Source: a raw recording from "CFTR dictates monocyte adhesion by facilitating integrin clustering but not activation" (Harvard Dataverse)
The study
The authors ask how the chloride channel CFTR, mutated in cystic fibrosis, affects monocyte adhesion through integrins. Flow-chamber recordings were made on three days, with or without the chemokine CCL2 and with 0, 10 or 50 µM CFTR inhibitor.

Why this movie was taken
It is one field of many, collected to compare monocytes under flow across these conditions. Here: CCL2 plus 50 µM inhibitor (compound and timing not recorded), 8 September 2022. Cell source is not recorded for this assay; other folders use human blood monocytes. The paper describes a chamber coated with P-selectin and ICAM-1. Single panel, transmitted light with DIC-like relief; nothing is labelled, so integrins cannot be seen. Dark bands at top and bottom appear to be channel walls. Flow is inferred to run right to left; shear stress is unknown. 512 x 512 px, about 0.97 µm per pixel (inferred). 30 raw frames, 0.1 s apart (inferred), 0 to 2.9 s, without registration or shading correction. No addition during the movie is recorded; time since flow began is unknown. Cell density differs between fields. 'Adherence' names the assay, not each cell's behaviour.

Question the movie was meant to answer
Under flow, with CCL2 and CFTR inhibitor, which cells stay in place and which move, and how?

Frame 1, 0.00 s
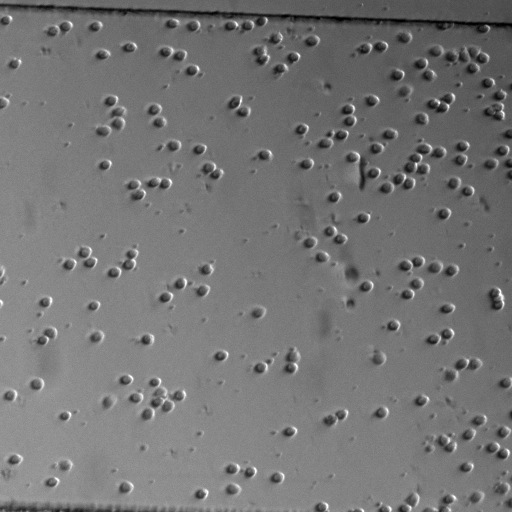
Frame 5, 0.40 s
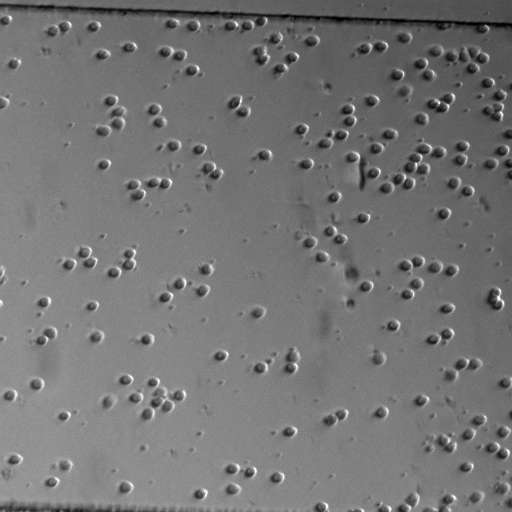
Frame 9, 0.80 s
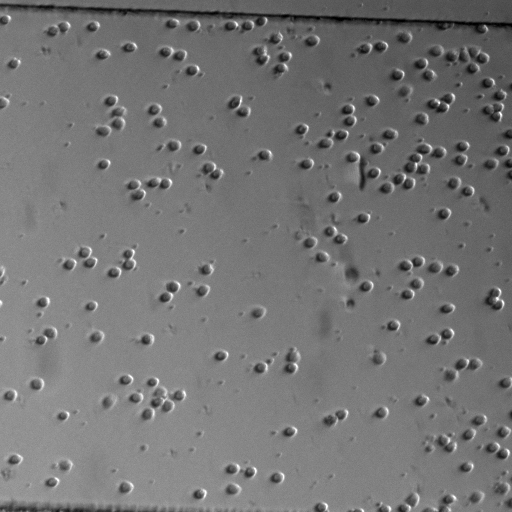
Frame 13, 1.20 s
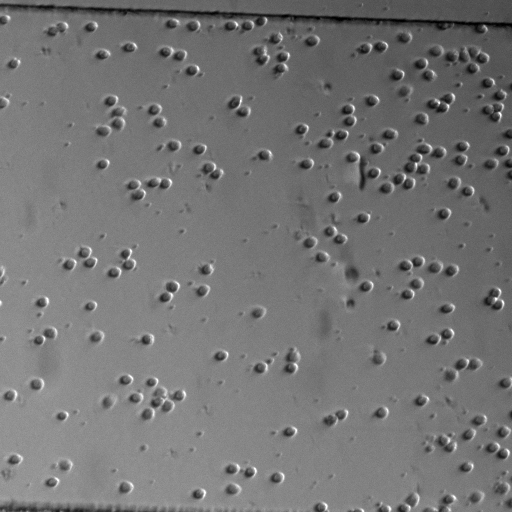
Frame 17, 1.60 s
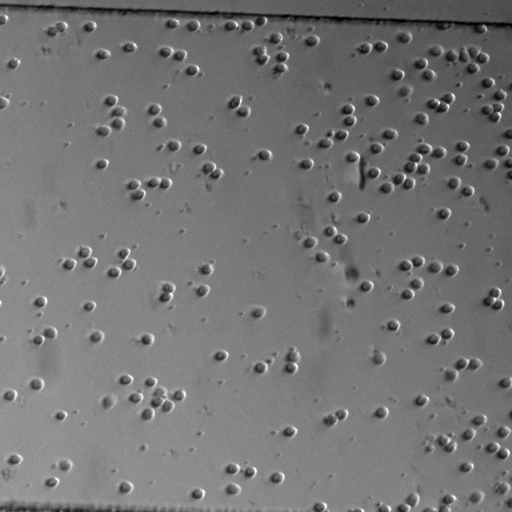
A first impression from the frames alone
A roller moves sideways toward a held cell before visible contact. Between about 0.4 and 0.8 s the mover travels diagonally. Its cross-flow shift is roughly 3-4 µm, comparable to its downstream shift early in the move, and by eye a gap of a few µm still separates the cells at 0.7 s. Flow around a fixed obstacle should deflect an oncoming cell away from the obstacle, so motion toward it suggests a force beyond simple streaming. Candidates are an unseen membrane tether between the cells, for example L-selectin with PSGL-1, or a swing about an off-axis substrate tether when another bond broke. Secondary capture through such bonds is known in leukocytes, but the tether here is a guess.

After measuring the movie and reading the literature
Rolling monocyte swings sideways into a held neighbour
In one movie, one monocyte that had been almost still for 0.3 s moved diagonally, about 3 µm across the flow, until it met a stuck neighbour; a swing about an off-centre attachment to the surface is the likeliest cause, but it was not seen, and a pull between the two cells is not excluded.

The tests that would settle the cause, a membrane dye and blocking antibodies, cannot be run on these movies. What follows concerns one event, and the mechanism is inferred.

What is seen: a monocyte sitting almost still, upstream of a held neighbour and to one side of it, lets go at about 0.4 s and moves 3.4 px downstream and 3.1 px across the flow by frame 8, with noise near 0.05 px. The sideways move is real. 'Before visible contact' is secure only to about 0.5 s, for 0.9 of the 3.1 px; by 0.6-0.7 s the gap is no longer resolved. The frames are raw, so projection or averaging did not make the movement, but the pixel size would hide a tether.

Crude obstacle flow predicts a small shift the other way. That does not single out the neighbour as the source of force, since a roller's path is set by its bonds.

Other rollers give mixed evidence. They do jump sideways without neighbours, by up to 1.7 px in clean cases. But none of those matches this event, so the reader's refuter is not met. Of 46 rollers with a cell diagonally downstream, 17 shifted mainly toward it and 18 away. Above 1 px the count is 8 to 4, or 4 to 1 without the low-contrast movie; this leans toward neighbours but is too small, and includes touching pairs. None of five other movies shows a toward-neighbour shift as large.

My preferred account, at about even odds, is a pivot about an off-centre surface tether after a bond broke. Start-stop steps fit it, and the nearest paper opened, on neutrophils rolling on P-selectin, says such pivots are expected. Against it, no tether is visible and the path fixes no pivot.

The neighbour stays in play. At 0.6-0.7 s its far half shifts 0.09 px toward the mover's side, beyond all 136 static controls. With the same mask there is no clear shift at 0.4-0.5 s; a narrower mask suggests one, but also before the move, and lacks controls. The shift is across the flow rather than along the line of centres, and pasted surrogate cells alone give about 0.03 px. So late coupling by contact or a short tether is possible, and a pull that started the move is not shown. Secondary capture between monocytes is already known.

The source paper could not be opened and the record is silent. What is left as new is a single unlabelled instance. Nothing here bears on CFTR or CCL2.

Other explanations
1. Cell-cell bond or membrane tether, about 20%. FOR: the held cell's far half shifts -0.088 px toward the mover's side (mean f7-8), beyond 136 of 136 static controls (single frames: 0.7% of controls as low at f7, 1.5% at f8, 0% at f9). A narrower far mask reads -0.07 px already at f5-6, but -0.05 at f4 before the move, and it has no control distribution. Mean heading points at the held cell. AGAINST: with the controlled mask f5-6 is within controls (-0.027, -0.029; 14-17% of controls as low); dx is near 0 at f7-8, so it is across the flow, not along the line of centres; pasted surrogate neighbours shift the fit by about 0.03 px, and one contaminated surrogate by up to 0.15 px in y.
2. Contact through unresolved microvilli or ruffles once the gap closes at f7-8, about 15%; it explains the late part, not the onset at f5-6.
3. Anchor, sling or platelet at the fixed faint crescent (167.9, 287), about 5%: it lies in the path, but steps head 26-53 deg while its bearing is 10 to -5 deg.
4. Streaming around the held cell, about 2%: wrong sign in models without a floor.
5. Drift, tracking or DIC artefact, about 2%.

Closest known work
PMC4928115 (opened), nearest. Same: rolling on P-selectin, tether break gives a microjump, and sideways (Y) motion with a pivot is said to be expected when the key anchor is off-centre. Differs: mouse neutrophils, high shear, dyed membranes, no held neighbour in the path.
PMC6527602 (opened). Same: review stating that L-selectin/PSGL-1 in trans lets adherent cells capture human monocytes (citing Lim 1998, not opened). Differs: bystander cells in flow, not a roller crossing a gap.
PMC8230032 (opened): tether and sling review; its references list Walcheck 1996 and Kunkel 1998 (not opened) on secondary capture.
PMC3110418 (opened): lateral deflection directed by patterned P-selectin edges.
PMC2745096: not in the collection.
Left as new: only one unlabelled instance of a sideways swing ending at a held monocyte, with a possible 0.1 µm recoil.

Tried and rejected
Rejected: global drift; wall tilt; obstacle streaming in simple models; tether to the fixed particle at (189,283) as an inextensible one, since the distance grows from 11.4 to 18.5 px.
Inconclusive: pivot fit; bias toward neighbours.
Uninformative: synthetic optical control with the mover's own patch, clipped before the held cell's far half.
Tracker limits: main track 0 is a squeezing cell with touching neighbours missed; removing it makes the isolated split 13:13 rather than 13:14. Rollers that jump too far per frame, or merge with a neighbour (3 excluded), are missed. Some 'static' tracks have single jumps up to 3.6 px, so unchecked large values may be tracker errors. The other2 jump at (171,45) is real and ends in contact with a held cell.

